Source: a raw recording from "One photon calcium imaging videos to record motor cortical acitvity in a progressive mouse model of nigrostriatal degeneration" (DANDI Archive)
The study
The authors repeatedly image primary motor cortex (M1) in MitoPark mice, which progressively lose nigrostriatal dopamine neurons, and in controls, during a reach-to-grasp task. They ask how cortical activity and skilled movement change as striatal dopamine declines.

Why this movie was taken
It is one of many recordings across mice and ages; this one is a non-parkinsonian control. Virally delivered CaMKII-GCaMP6f (brighter when calcium rises as a neuron fires) labels excitatory neurons, listed as layer 5 corticospinal cells, seen from the side through a prism GRIN lens with a head-mounted one-photon microscope in a freely moving mouse. Left: fluorescence with out-of-focus glow; blood vessels look dark. Right: same field, local dF/F minus its 25 px blur, which removes field-wide changes, zeroed at each pixel's 25th percentile; -0.5% black, +5.8% white. Vessel edges can show here through motion or width changes. The clip (0 to 59.45 s, 171 frames) is an excerpt of a longer session; 7 raw 20 Hz frames are averaged per frame (0.35 s), so faster events blur. No motion or bleaching correction was applied. Scale and reach times are not given; the picture may be rotated or mirrored. The excerpt was not chosen for its content.

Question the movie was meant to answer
Which cells in this control M1 field change their calcium signal during the minute, when, and how are they distributed?

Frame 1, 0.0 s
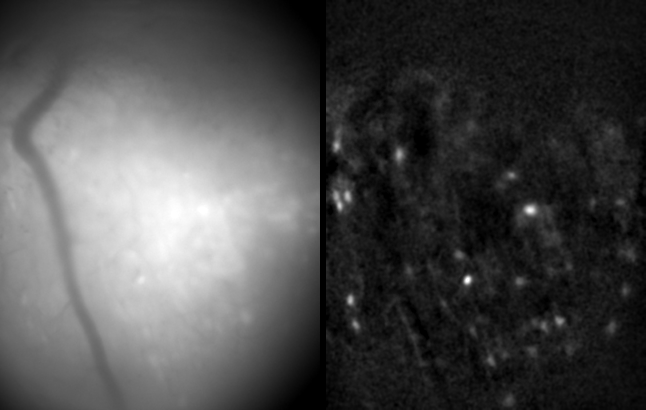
Excitatory neurons of mouse M1 are caught here with a scattered minority already in raised calcium. These CaMKII-GCaMP6f cells are listed as layer 5 corticospinal neurons, whose axons normally carry motor commands to the spinal cord. When such a cell spikes, voltage-gated channels admit calcium, GCaMP6f binds it and brightens, then dims over roughly a second or less as calcium is cleared, so sustained brightness usually means repeated firing. Dopamine, from midbrain inputs and indirectly through basal ganglia-thalamic loops, is thought to shape this activity; this control supplies the intact reference for the study.

At the start, the two strongest somata, both in the tissue on the broad side of the large blood vessel, stand well above their own low baselines and are also visible in the raw fluorescence. A tight group of three or so cells and a separate pair are active across the vessel, with weaker cells scattered deeper into the field. Most of the labelled tissue is near baseline, and the dim end of the field shows no clear active cells, perhaps from weak labelling or light collection. Faint oblique streaks may be dendrites, though those beside the vessel could be its moving edge. One frame cannot tell whether these cells are rising or decaying, or what the mouse is doing.

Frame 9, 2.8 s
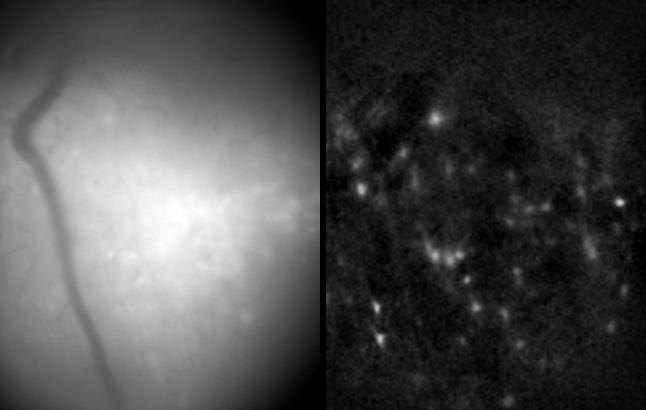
The population hands activity from one small set of corticospinal cells to another within three seconds, rather than sustaining one ensemble. One of the two strongest cells at the start is back near baseline by about 1.4 s, as are the group and pair across the vessel, then it rises again around 2.1 s within a row of three or four neighbours; the other stays high until about 1.7 s, then fades, which suggests more prolonged firing. Three other cells, widely separated, brighten around 1.0 to 1.7 s. As the row dims, by 2.4 to 2.8 s another cluster of three or four neighbours rises together on the broad side, while different cells across the vessel light up. Shared synaptic input probably recruits these clusters, though scattered light could exaggerate their synchrony. The turnover would suit changing motor output, but behaviour is unknown.

From 0.3 to 1.7 s the vessel darkens along its length and a diffuse patch appears in its bend. The tissue as a whole shifts sideways slightly over the same time, so brain motion explains most of the vessel change; a neuropil rise could still add to the patch. The fine streaks came and went with it, so the earlier dendrite reading is weaker.

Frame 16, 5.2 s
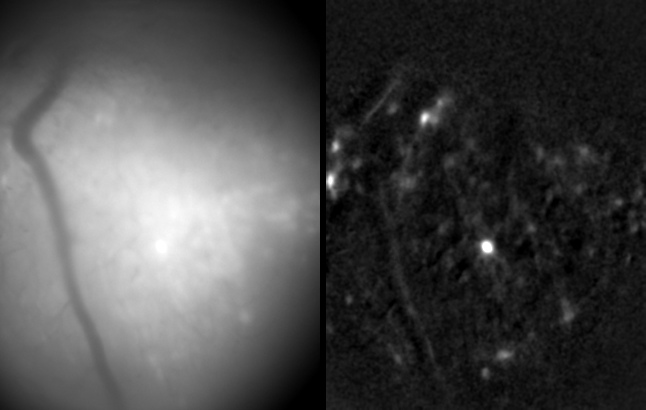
Activity in this M1 population shifts from many modestly active cells to a few strong ones. The cluster that rose together by 2.8 s fades over the next second or so, and other scattered cells rise and fall, including one central cell that peaks near 3.5 s. From about 4.2 s a single soma on the broad side climbs steadily to the strongest signal here by 5.2 s, bright even in raw fluorescence. That ramp suggests a spike burst adding calcium faster than it is cleared.

Near the vessel's bend, one cell stays raised from 2.8 to 4.5 s, a second peaks around 4.2 s, and a third, touching the first, takes over by 4.9 s. Two cells across the vessel also strengthen at the end.

At 4.5 s vessel edges and fine relief appear across the tissue, then partly fade, probably from brain displacement. This could mask weak cells and hints at movement, but no reach can be inferred. The strong somata hold their positions, so their rises are probably calcium.

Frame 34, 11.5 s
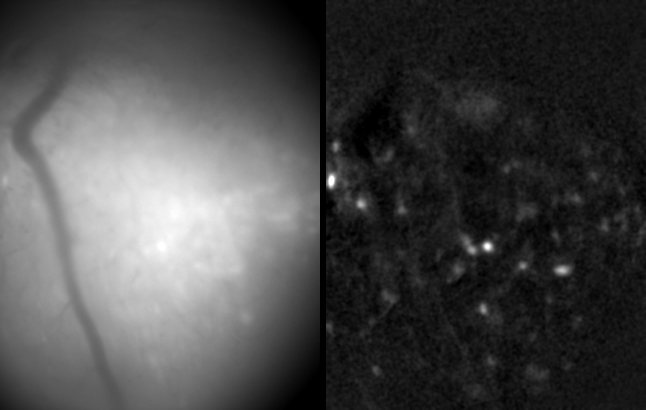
One corticospinal soma keeps its calcium high for more than six seconds while its neighbours take turns. The cell that ramped up by 5.2 s dips around 6.6 s, climbs again to its strongest near 8.4 s, then weakens by 11.5 s without reaching baseline. GCaMP6f would decay far sooner after a single burst, and the dip and second climb point to at least two bouts, so this neuron is firing repeatedly, perhaps through persistent synaptic drive; this revises the earlier reading of one burst.

Around it, cells on the side away from the vessel light up from 6.3 s and are strongest near 7 to 8.4 s, then mostly fade. From 8.8 s, cells on its vessel-facing side and below become active, peaking at 9.1 s, and by 11.5 s a new, more distant cell is strong. This looks like changing local recruitment, not proof of a travelling wave. The dark ring around the strong soma comes from blur subtraction, not inhibition.

The cells near the bend fade by 6.3 s, while two cells at the edge of the field across the vessel stay raised with shifting dominance. The long vessel edge fades after about 8 s, as the tissue shifts sideways.

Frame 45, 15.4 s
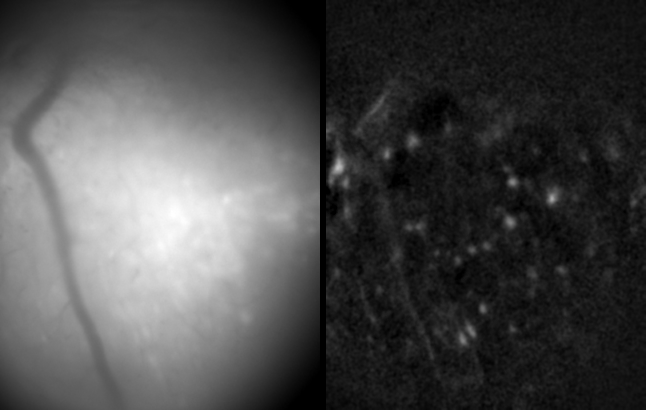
The long-firing corticospinal soma finally winds down, and dominance passes to its neighbours. Its signal falls steadily from 11.5 s and is faint by 15.4 s. A drop over several seconds is slower than GCaMP6f decay after a single burst, so firing probably tapers. The adjacent cell on its vessel-facing side, already active earlier, flares again at 14.0 s, and the next one along peaks at 14.3 s, together with a soma farther below; all then dim. Local or shared input could produce this order, but one pass does not show a spreading wave.

Other neurons keep their own timing. The more distant cell strong at 11.5 s weakens by 13.3 s and rebounds at 14.0 s, suggesting separate bursts. A farther cell rises around 12.9 s and stays raised through 15.4 s. Two near the bend peak at different times, and a close pair appears at 15.4 s, though its streaked shape may include motion.

Vessel edges sharpen from 14.7 s, probably through displacement, so thin lines there are not evidence of dendrite activity.

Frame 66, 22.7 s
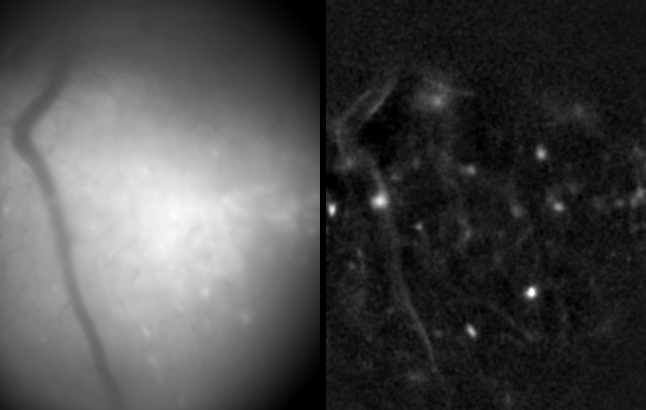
Corticospinal neurons in this control field return in separate episodes, instead of one cell dominating as before. The strongest soma on the broad side peaks at 16.8 s, fades to near baseline by 18.9 s, then is strong again from 21.3 to 22.7 s. The dark gap means calcium was cleared between episodes, so two bouts of firing are likely. Across the vessel, one soma flares at 16.1 s and decays over about two seconds; another, nearer the field's edge, then rises to a peak near 19.6 s, sinks slowly, and climbs again by 22.7 s, also as two bouts. One member of the close pair seen at 15.4 s returns by itself at 21.7 s, which makes pure motion a poorer explanation for that pair.

Nearer the dim end of the field, a neighbouring pair peaks around 16.8 s. Activity then shifts to adjacent cells by 18.9 s, and at 21.7 s two are bright, one outlasting the other. Shared input with different spike timing could produce this.

A soma beside the vessel appears at 18.9 s, dips at 21.7 s and returns at 22.7 s. Vessel edges partly follow it, but they were clear at 16.8 s without it, so calcium probably contributes. The diffuse glow near the bend at 22.7 s could be neuropil, an out-of-focus cell or displacement.

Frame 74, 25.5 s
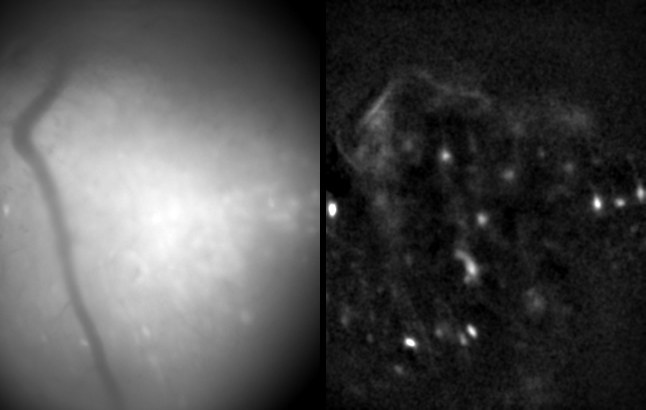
Activity passes to new groups of corticospinal neurons, one of them a local cluster. The cell from the earlier close pair, still raised at 22.7 s, dims and then flares by 23.8 s with two immediate neighbours. The trio is strong near 24.1 s, and one member outlasts the others, so shared input with different firing durations is plausible. Meanwhile the previously dominant soma fades over about two seconds. At the edge of the field farthest from the vessel, a row of three cells builds from about 23.8 s, its members peaking at different moments, and another soma beside the lower vessel rises by 25.2 s. The edge cell across the vessel stays high and rises further, to the strongest signal in the field, which takes repeated firing.

A curved, elongated signal emerges faintly at 24.5 s and is strong by 25.2 s. It could be a soma with a calcium-filled proximal dendrite, or touching cells; motion could contribute.

The vessel brightens along its length until 23.1 s, then fades, probably from displacement or a width change. The soma beside it outlasts most of this, supporting a calcium contribution.

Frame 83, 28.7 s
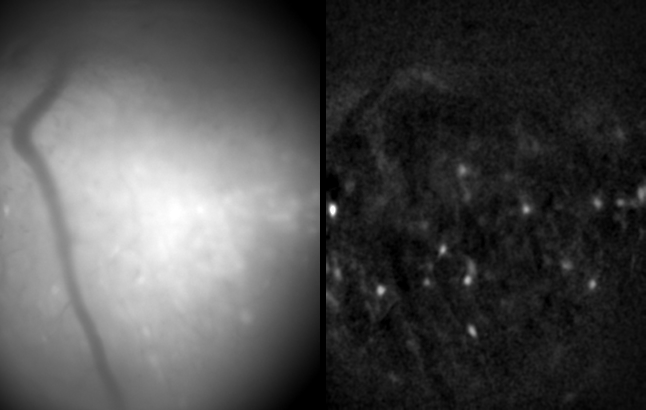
Corticospinal activity thins on the broad side of the vessel, then returns in a different set of cells. From 25.9 to 27.3 s the soma near the lower vessel fades and the trio shrinks to one member, which stays bright to 28.0 s and then weakens, probably as its firing tapers. The row at the edge farthest from the vessel lasts longest as a group, still lit at 28.0 s and low by 28.7 s. By then separate cells light up in the middle of the field. The cell across the vessel stays high throughout, so sustained firing there coexists with turnover elsewhere.

The curved signal separates into two bodies by 26.6 s; the upper one dims and the lower one strengthens alone at 28.7 s. Touching cells now seem likelier than one soma with a dendrite, and the lower body sits where one of the two strongest somata was at the start of the clip, so that neuron has probably become active again. Across the vessel, a thin process-like signal ending in a bright spot appears at 27.6 s, perhaps a dendrite; a rounder soma beside it dominates at 28.7 s.

The vessel brightens along its length from 25.9 s and fades by about 28 s, probably through displacement or a width change, so weak cells beside it are uncertain.

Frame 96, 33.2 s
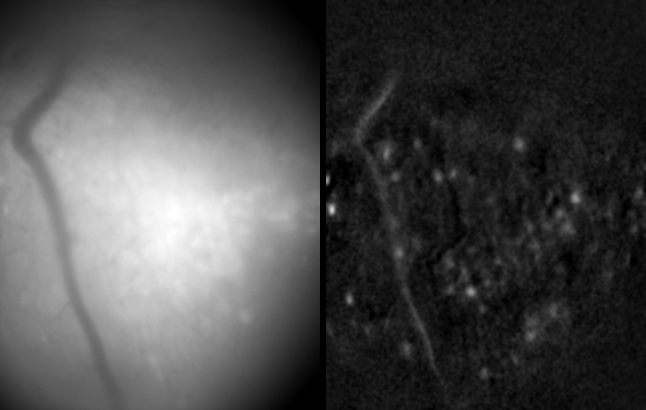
Activity passes through a local chain of neighbouring corticospinal neurons, then becomes weaker and more scattered. The lower of the two touching cells stays bright through 30.1 s and fades over the next second or two, probably as its firing tapers. As it dims, several adjacent somata rise by 30.4 to 30.8 s; two are strong at 31.8 s and weaken by 32.5 s. Shared input arriving at slightly different times could explain this handover.

Elsewhere, a cell lit at 28.7 s is joined by its immediate neighbour at 30.1 s, and both are faint by 30.8 s. Across the vessel, two somata flare at 30.1 s; one returns at 33.2 s, suggesting separate bursts. The long-active cell there begins a slow decline after about 31 s, while a second one at the field's edge rises abruptly at 30.8 s, peaks near 31.3 s and also sinks. A broad, soft-edged soma peaks around 31.8 to 32.5 s, probably below or above focus.

From 32.9 s the vessel brightens along its length, and by 33.2 s a thin dark branching line appears and the tissue turns grainy. The whole tissue shifts sideways at this moment, so displacement is the likely cause, and the many weak new spots are uncertain.

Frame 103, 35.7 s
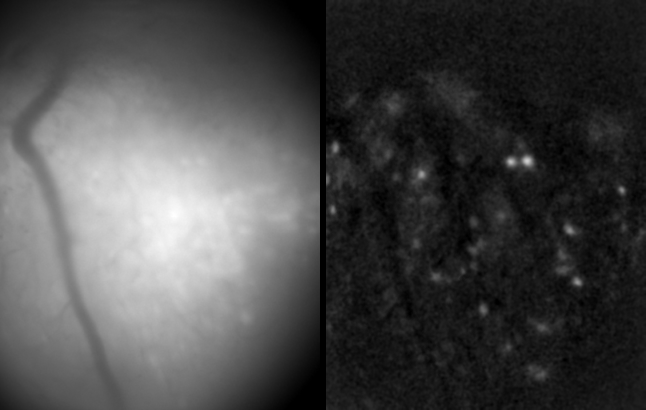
Corticospinal activity condenses from many weak, clustered signals into a few strong cells, led by two immediate neighbours. Two groups on the broad side, one above the other, build through 33.9 s and lose most of their activity by 35.0 s. A few separate somata in that region remain bright or newly rise, so the groups' members probably fire for different durations. One member of the neighbouring pair is bright by 35.0 s, and the other joins by 35.3 s. At 35.7 s the first is already dimming while the second stays strong, as expected from shared input with offset spike timing.

A soma beside the vessel's bend flares at 33.6 to 33.9 s and fades by 35.0 s, fitting a short burst. Across the vessel, the long-active cell goes on declining and nears baseline by 35.7 s, roughly 17 s after it first rose, probably as its firing tapers.

The vessel's brightness fades after 33.9 s, but the dark branching line persists to 35.3 s, perhaps a small vessel. Streaks at 35.3 s suggest displacement; the compact pair outlasts them, supporting real calcium rises.

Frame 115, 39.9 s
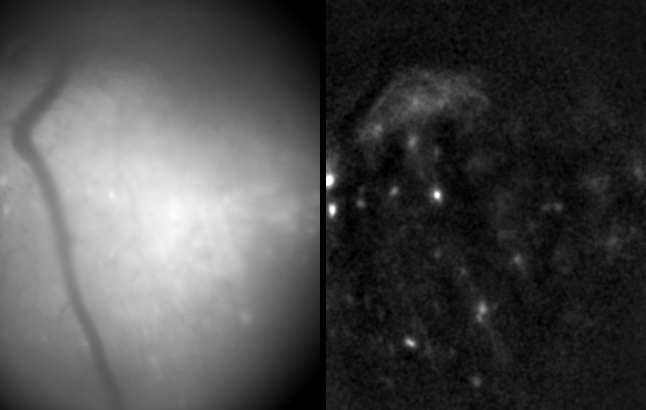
Corticospinal activity in this field passes from brief, scattered episodes to a few strong somata. The neighbouring pair loses most of its signal by 36.4 s, as expected after short bursts. A soma far from the vessel, where one was strong at 11.5 to 14 s, peaks at 36.4 s and is still active with a close neighbour at 37.1 s, when several cells near the vessel's bend also light up. Most of these weaken by 37.8 s, and a different close pair flashes at 38.8 s and fades by about 39.5 s.

Across the vessel, one soma strengthens from 38.5 s, and by 39.9 s it and a neighbour are strong enough to show in raw fluorescence. That neighbour is in the place of the long-active cell of 18 to 35 s, so the same neuron has probably begun a second long episode. A broad-side soma active at 37.8 s nearly fades by 39.2 s, then returns brighter, suggesting two bouts of firing.

The vessel darkens from 36.0 to 37.1 s and brightens at 38.2 to 38.5 s, following sideways shifts of the tissue. By 39.9 s that has gone, yet a diffuse arc spreads inside the bend, making neuropil or out-of-focus cells plausible, though local tissue movement remains possible.

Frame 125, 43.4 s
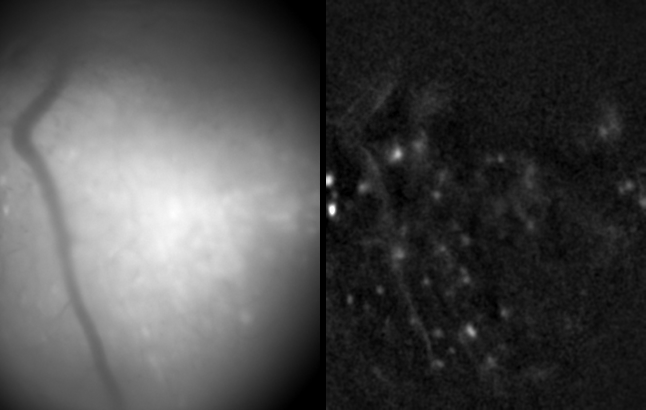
Corticospinal activity spreads again from a few strong somata to many weaker ones, while two cells across the vessel stay high throughout, probably by repeated firing. A third soma between those two brightens by 41.6 s and is nearly gone by 43.4 s, so close neighbours can differ greatly in firing duration. The bright central soma on the broad side dims gradually over about three seconds, slower than decay after one burst, so its firing probably tapers.

New activity takes over: a cell inside the bend appears by 41.6 s and is still bright at 43.4 s, while a close pair farther from the vessel peaks at 42.3 s and fades. Small somata lower down flicker on from 40.9 s. At 42.7 s the same lower trio that fired together near 24.1 s lights up again and shrinks to the same dominant member. This repeat makes common input a better explanation than chance, though scattered light from the brightest cell could still exaggerate it.

The diffuse arc contracts to a patch by 40.6 s, then fades, leaving its source unresolved. Vessel edges come and go, probably through displacement, so the new spot beside the vessel at 43.4 s is uncertain.

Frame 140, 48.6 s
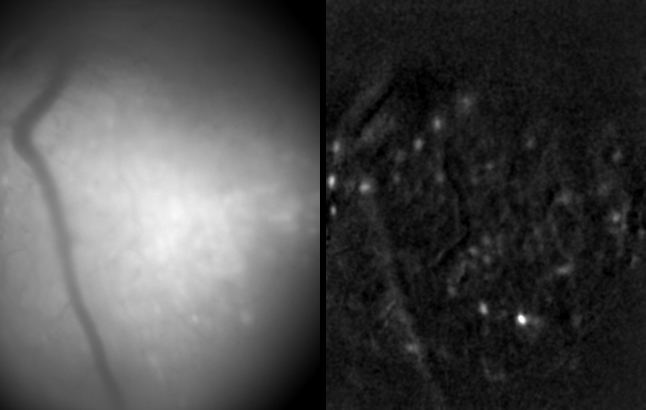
Activity in this M1 field moves from the vessel's bend to a lower broad-side group, while a few corticospinal cells near the vessel remain active. The soma inside the bend peaks around 44.1 s and fades by 46.2 s. Nearby, another is bright at 46.2 s and weakens slowly, joined by a neighbour by 47.6 s. A soma at the vessel's far edge flares to the strongest signal in its neighbourhood at 45.5 to 46.2 s, then declines over the next three seconds without a second rise. Of the long-active pair across the vessel, the lower member dims more, so its firing probably tapers first. A central soma rises at 44.4 s, is strongest at 45.5 s and is gone by 46.9 s.

Lower on the broad side, one soma is bright at 45.8 to 46.2 s, nearly gone at 47.2 s, then flares far more strongly at 47.9 to 48.3 s, suggesting two bouts of firing. Neighbours light up between these bouts, consistent with shared input but different spike timing.

The doubtful vessel-side spot from 43.4 s vanishes with the edge, favouring displacement. The dark branching line seen near 33 to 35 s returns at 48.6 s, again as the tissue shifts, supporting a small vessel displaced against its surroundings.

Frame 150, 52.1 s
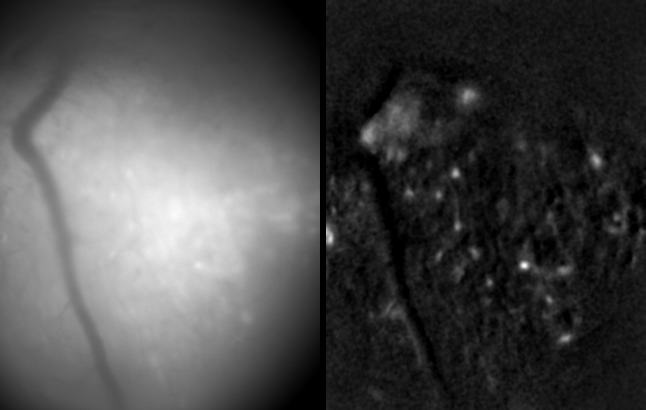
Activity in this M1 field moves through neighbouring corticospinal cells and ends with one in a second bout. The lower broad-side soma drops to less than half of its 48.3 s peak by 49.3 s, as expected after a short burst, while several cells nearby light up. One of these is bright at 49.3 s, weak at 50.4 s and strong again from 51.4 s, and its neighbour, the recurring soma far from the vessel, peaks at 49.7 and again at 50.8 s, suggesting two bouts in each. A central soma peaks around 49.7 to 50.4 s and fades gradually, so its firing probably tapers. Beside it, another soma flashes at 50.7 s with a short tapering stalk, perhaps a proximal dendrite.

Across the vessel, the earlier active cells fade, but a different soma at the field's edge stays raised from 49.0 s, with a second rise at 51.4 s. A soft-edged cell toward the dim end, lit from about 51 s, persists to 52.1 s, probably out of focus.

Two compact spots in the bend brighten from about 49.5 s, before the vessel darkens, so cells there are probably active. By 52.1 s the vessel darkens and a diffuse patch surrounds them as the tissue shifts sideways; the diffuse part is therefore probably displacement. A thin line joining two central spots follows the small vessel's course, so it is weak evidence for a dendrite.

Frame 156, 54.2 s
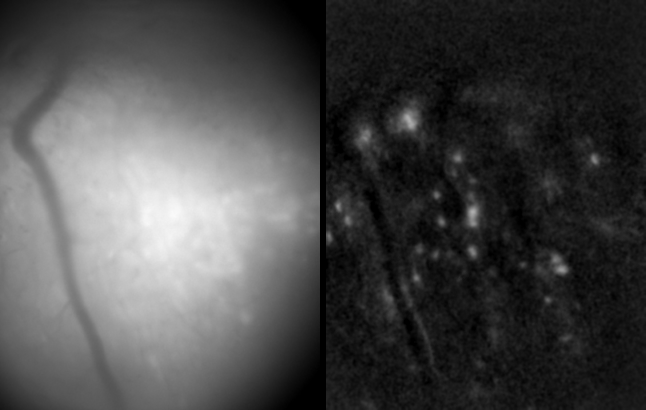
Corticospinal activity passes between close neighbours in several parts of the field, while a single soma far from the vessel gives the strongest signal. That soma, already rising at 52.1 s, peaks at 52.5 to 52.8 s and decays over about a second and a half, longer than one brief burst would leave, so firing probably continues for part of it. In the vessel's bend, the diffuse patch condenses into a compact spot, separate from the two seen earlier, which is strongest at 53.2 s and still bright at 54.2 s although the vessel's darkening has largely eased by 53.9 s. Calcium in a cell, perhaps slightly out of focus, therefore probably adds to the displacement there.

In the centre, one soma peaks at 52.5 s and fades; a neighbour flares at 53.5 s, then an elongated signal, perhaps two touching cells, appears at 54.2 s. On the broad side, the soma in its second bout dims by 52.8 s as an adjacent cell rises, and a close pair there is bright at 54.2 s. Shared input with offset spike timing could explain these handovers.

The thin line doubles at 53.2 s and vanishes with the vessel's darkening, further weakening the dendrite reading.

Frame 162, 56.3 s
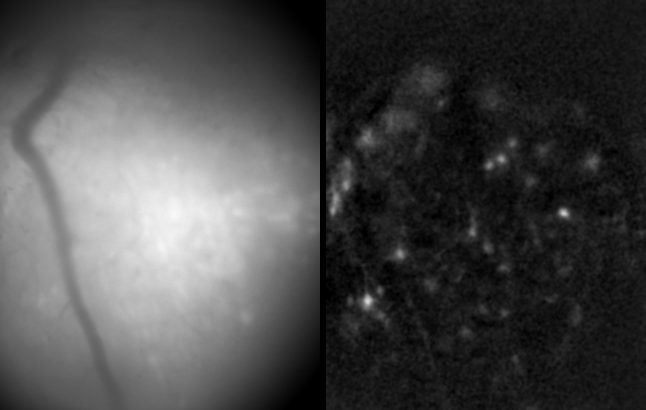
Activity in this M1 field largely resets, then resumes in a different set of corticospinal cells. The central elongated signal and the broad-side pair fade by 55.3 s, leaving few strong somata. One soma toward the dim end then rises, peaks at 55.6 s and weakens by 56.3 s as two immediate neighbours light up beside it. Across the vessel, a small soma bright at 55.3 to 55.6 s gives way to a close neighbour that is strong by 56.3 s. Shared input with offset spike timing could explain both handovers. A broad-side soma appears at 55.6 s and strengthens quickly, enough to show in raw fluorescence, which suggests a fresh burst.

The vessel's edges brighten at 54.6 s as streaks cross the tissue, probably from displacement, so some of the dimming may be masked or shifted signal. In the bend, the two compact spots weaken into diffuse glow, which spreads along the vessel with a dark edge; displacement again seems likely. The elongated signals at the far field edge could be cells or moved tissue.

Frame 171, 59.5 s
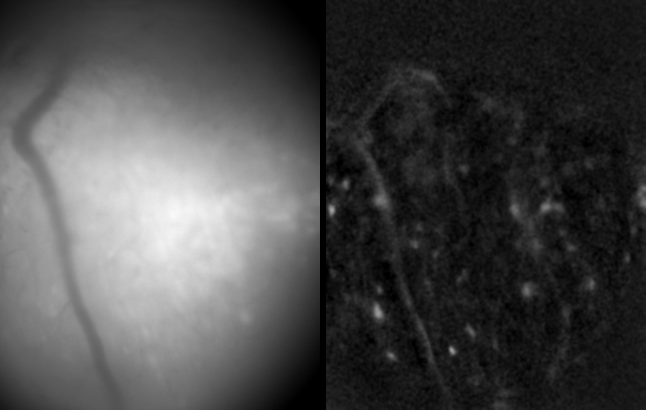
Activity in this M1 field concentrates across the vessel, then returns to scattered broad-side cells as the excerpt ends. The elongated signals at the far edge brighten at 56.7 s and resolve into about four compact spots by 57.4 s, which then fade at different rates; this revises the last note, favouring a cluster of active cells over moved tissue. The lowest of the four is in the place of the cell that was active for so long earlier, and the spot next to it matches the brief neighbour of 41.6 s, so known neurons have probably been recruited again. Lower down, the strong soma dims as its neighbour climbs to a peak at 57.7 s. By 58.1 s three adjacent cells are active, then weaken, and one strengthens again at 59.5 s, suggesting shared input with unequal firing. A thin line leading to this group from 56.7 to 58.1 s may be a dendrite or a vessel edge.

The bright broad-side soma fades within about 1.5 s, as expected after a short burst. New cells light up lower down by 58.8 s and centrally at 59.5 s, but the vessel brightens at 59.5 s too, probably from displacement, so the streaked central signals are uncertain.

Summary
Excitatory neurons of control mouse M1, listed as layer 5 corticospinal cells, admit calcium when they spike, so GCaMP6f reports their firing with a decay of roughly a second or less. Throughout the minute, a changing minority of somata is active against a mostly quiet field: of about 140 spots that flash at some time, roughly ten are up at any moment. At 0.0 s two broad-side cells lead; by 2.8 s other cells have replaced most of the first set. One soma then ramps from 4.2 s, dips, peaks near 8.4 s and is faint by 15.4 s, so it fires repeatedly. The longest and strongest signal is a cell across the vessel, raised from about 18.5 to 35 s in successive rises and again from about 39 to 49 s. Many cells return: nearly half of the spots have two or more separate episodes, and one lower trio fires together near both 24.1 and 42.7 s. Vessel edges repeatedly brighten or darken, mainly because the tissue shifts sideways. Connectivity, spikes and behaviour are not shown, so shared input and motor roles remain inferences.

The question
The movie answers this partly. Strong, compact somata change clearly: the soma active from about 4.2 to 15 s, the one peaking at 16.8 s and again at about 22 s, the pair at 35.0 to 35.7 s, the lower soma at 45.8 and 48.3 s, a row at the edge farthest from the vessel at about 24 to 28.5 s, a far soma that returns near 12, 36.5 and 51 s, another far soma at 52.8 s, and the cells across the vessel at 18.5 to 35, 38.5 to 49 and 57.4 s. Active cells lie on both sides of the vessel, singly and in small clusters, with almost none at the dim end, where poor labelling or light collection could hide them. Weak or vessel-side signals at 33.2, 52.1 and 59.5 s are uncertain. Exact cell counts and onsets, and any relation to reaching, need motion correction, source extraction and behavioural timing.

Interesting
1. Firing durations differ widely: a typical episode stays raised for one to three seconds, whereas one soma stays up for about ten and another across the vessel for about seventeen. Clips of the same mouse two weeks younger and of another control also contain episodes longer than ten seconds, so these are not peculiar to this minute. This could reflect persistent synaptic drive or distinct cell subtypes. I am confident of the difference, but not of its cause. Full-rate, motion-corrected traces over repeated sessions, with retrograde labelling from the spinal cord, would test it.

2. Adjacent cells often activate together or hand over within seconds (24.1, 30.8, 35.0 to 35.7 s), and one trio repeats at 42.7 s. Co-activity is well above time-shuffled chance only between spots within about two soma widths, and is gone beyond that. Shared local input fits, but so does scattered light, which acts over the same short range. Confidence is high for the short-range co-activity and moderate to low for its cause. Demixing, then two-photon imaging, would separate them.

3. The large vessel changes along its length repeatedly, sometimes with a thin dark branching line, probably a small vessel (33.2, 48.6 s). The contrast between its two edges closely follows sideways shifts of the whole field, each a small fraction of the vessel's width, so brain displacement is the main cause of the edge signals; brightness changes along its core could still include small dilation or blood-volume changes. Synchronised video or accelerometry would show whether the shifts accompany movement.

